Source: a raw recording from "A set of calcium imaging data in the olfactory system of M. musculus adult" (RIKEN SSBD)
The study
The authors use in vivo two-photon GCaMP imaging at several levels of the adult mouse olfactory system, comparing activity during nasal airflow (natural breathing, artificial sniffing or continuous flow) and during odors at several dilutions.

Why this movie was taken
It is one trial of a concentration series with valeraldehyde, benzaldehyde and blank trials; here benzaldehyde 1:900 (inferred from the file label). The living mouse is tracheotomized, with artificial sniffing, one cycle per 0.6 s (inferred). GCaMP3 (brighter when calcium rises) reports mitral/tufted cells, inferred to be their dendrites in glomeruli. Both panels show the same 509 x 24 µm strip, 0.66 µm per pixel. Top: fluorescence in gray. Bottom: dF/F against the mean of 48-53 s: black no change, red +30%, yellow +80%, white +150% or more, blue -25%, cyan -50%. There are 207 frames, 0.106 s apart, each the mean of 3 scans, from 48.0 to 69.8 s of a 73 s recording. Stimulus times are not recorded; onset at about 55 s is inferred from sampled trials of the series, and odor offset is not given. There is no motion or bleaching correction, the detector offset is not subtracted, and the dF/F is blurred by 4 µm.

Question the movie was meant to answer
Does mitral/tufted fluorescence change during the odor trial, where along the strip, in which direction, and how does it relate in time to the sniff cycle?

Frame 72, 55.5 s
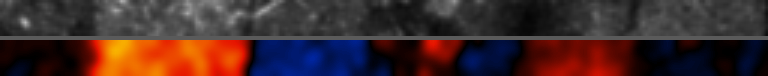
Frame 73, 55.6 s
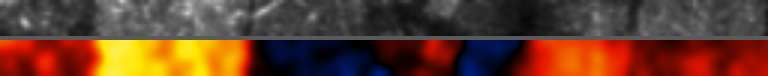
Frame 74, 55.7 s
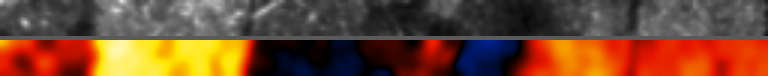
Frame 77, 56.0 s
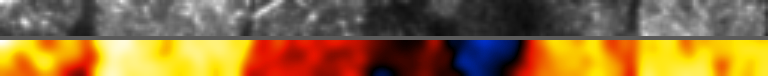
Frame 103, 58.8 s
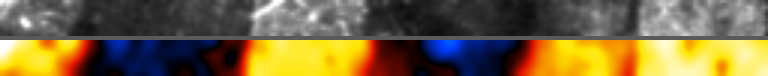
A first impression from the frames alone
The first and strongest responder shuts down while odor still drives its neighbours. Seen: mitral/tufted calcium in this patch jumps at 55.5 s and holds near 100% above baseline until 56.5 s. It then falls through about 25% at 57.8 s to below baseline by 58.8 s, with almost no sniff beat. Three other excited regions and the bright-process glomerulus keep pulsing until 61.0 s, so odor offset, focus loss or bleaching does not explain it. Inference: the best-matched sensory neurons may be driven into depolarization block or adaptation, or interneurons may shut down their terminals or the dendrites. The fall below baseline and the lost airflow beat mean more than a fading odor response. The earlier summary reports a faster collapse at 1:300, which fits a drive-dependent process but is not visible in this movie.

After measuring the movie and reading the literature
First-responding glomerulus goes silent while odor continues
In both benzaldehyde trials examined, the smell-processing unit that answered first fell silent within about three seconds and lost its breathing-linked rhythm while its four excited neighbours kept responding, which resembles a shutdown already described in mice; its cause cannot be seen in these movies.

What cannot be settled comes first. These movies show mitral/tufted calcium only, in one mouse with one trial per dose, so the cause of the shutdown is untested. Two later checks also went against the drive-dependent reading.

The event itself is real. In benzaldehyde 1:900 one glomerulus-like patch is first to respond, at +45% when the best neighbour is at +16%. It dominates the first second but three neighbours peak higher. Over about four sniffs its calcium steps down (172, 145, 83, 33, 3% per cycle), crosses baseline near 58.7 s and stays below even its normal beat troughs until offset, while four of four other excited regions remain at +75 to +102% and beat with each sniff. Its own beat falls from about 4-5% to 0.6%. Focus, drift, saturation, bleaching, averaging and display are excluded as far as the pixels allow.

It occurs in 2 of 2 benzaldehyde trials, earlier and with longer silence at 1:300, and in 0 of 2 valeraldehyde trials and 0 of 1 blank. Two trials give an ordering, not a dose law.

The first reader argued that the fall below baseline and the lost beat mean more than a fading response. They do not by themselves. Region C shows both without prior excitation, other glomeruli show both after the odor ends, and the patch itself goes silent again at 68.6-69.8 s with no odor (-11.6%, beat 0.4%). Nor does drive predict shutdown: over 17 excited glomerulus-trial pairs adaptation is unrelated to first-cycle size, and with valeraldehyde the first, strongest region D keeps responding. Still in favour of failing input are the early, fast onset with benzaldehyde, the near-synchronous collapse of the patch, and its earlier timing at the higher dose. I put peripheral failure at about 50% and inhibition at about 35%.

The waveform is already published. PMC11633753 reports that the glomerulus most sensitive to an odor switches at high concentration to complete adaptation below baseline, in mitral/tufted dendrites and in sensory terminals, with depolarizing block modelled. Its index, 1.15, is close to 1.10-1.13 here. PMC8059884 shows concentration-dependent adaptation of the glutamate input. What remains here is benzaldehyde, a patch still first at the silencing dose, no rebound by 69.8 s, and the loss of the airflow beat, which is not specific.

The probable source paper could not be read; the file name suggests its Figure 6 or S6 uses these trials.

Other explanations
1) Bulbar inhibition (intra- or interglomerular) or receptor-level inhibition, about 35%. For: C shows the silent state without excitation, deeper at 1:300 (though C was already drifting down there); P becomes silent again late without odor. Against: P's shutdown follows excitation after a delay while all four neighbours hold steady at 1:900; GABA-B/D2 mechanisms did not explain the similar case in PMC11633753 (GABA-A not examined by me).
2) Ordinary adaptation plus undershoot, no block, about 10%. For: graded fall; other pairs adapt to differing degrees. The pixels cannot separate this from peripheral failure.
3) Mitral/tufted depolarization block, about 3%: dendritic calcium would be expected to stay high.
4) Focus loss, drift, bleaching, odor offset, display, averaging: under 2%. GCaMP3 saturation is unlikely, as A and E reach similar levels and keep pulsing.

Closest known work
PMC11633753 (opened; Sci Adv 2024), nearest. Same: two-photon GCaMP in mitral/tufted glomeruli of urethane-anesthetized mice; the most odor-sensitive glomerulus switches at strong concentration to fast, complete adaptation below baseline (index 1.15 for 60 s stimuli; P 1.10 and 1.13, a check, computed slightly differently); also in receptor-neuron terminals; depolarizing block modelled; a second odor-glomerulus pair (hexyl acetate) behaves alike. Different: esters, not benzaldehyde; there the glomerulus was no longer first at the strong dose, P still is; they saw a large rebound, P shows none by 69.8 s; the passages read contain no airflow-beat readout. That P is the most sensitive receptor for benzaldehyde is not shown.
PMC8059884 (opened): glutamate input to mitral/tufted dendrites can switch from sustained to highly adapting with concentration; suppression nearly always accompanies reduced glutamate.
PMC7198493 (opened): OMP-null receptor neurons are silenced after bursts by depolarization, including with mechanical stimulation; mutant cells.
PMC11908152 (opened): non-monotonic mitral/tufted glomeruli, more in sensitive ones, explicitly not rapid adaptation.
PMC5890244 (opened): strongest ligand gives an early stereotyped transient in sister cells; first sniff only.
PMC6597857 (opened): no match for the terms searched.
Lecoq 2009 (peripheral adaptation): cited in the above, not opened.

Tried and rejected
Focus or drift (texture correlation with shift search), saturation, repeated frames and baseline drift: rejected. Abrupt block at one instant: rejected, the fall is graded over about 4 sniffs. Travelling edge within the patch: half-falls nearly identical. Fixed-duration refractory state: does not fit simply, as the beat returns about 4 s after zero crossing at 1:900 but about 7 s at 1:300. Dip and lost beat as marks of a block: rejected. 'Shutdown follows drive' as a rule across glomeruli: rejected over 17 pairs. Not possible here: full dilution series, axon-terminal movies, drugs, z-stack, repeats.

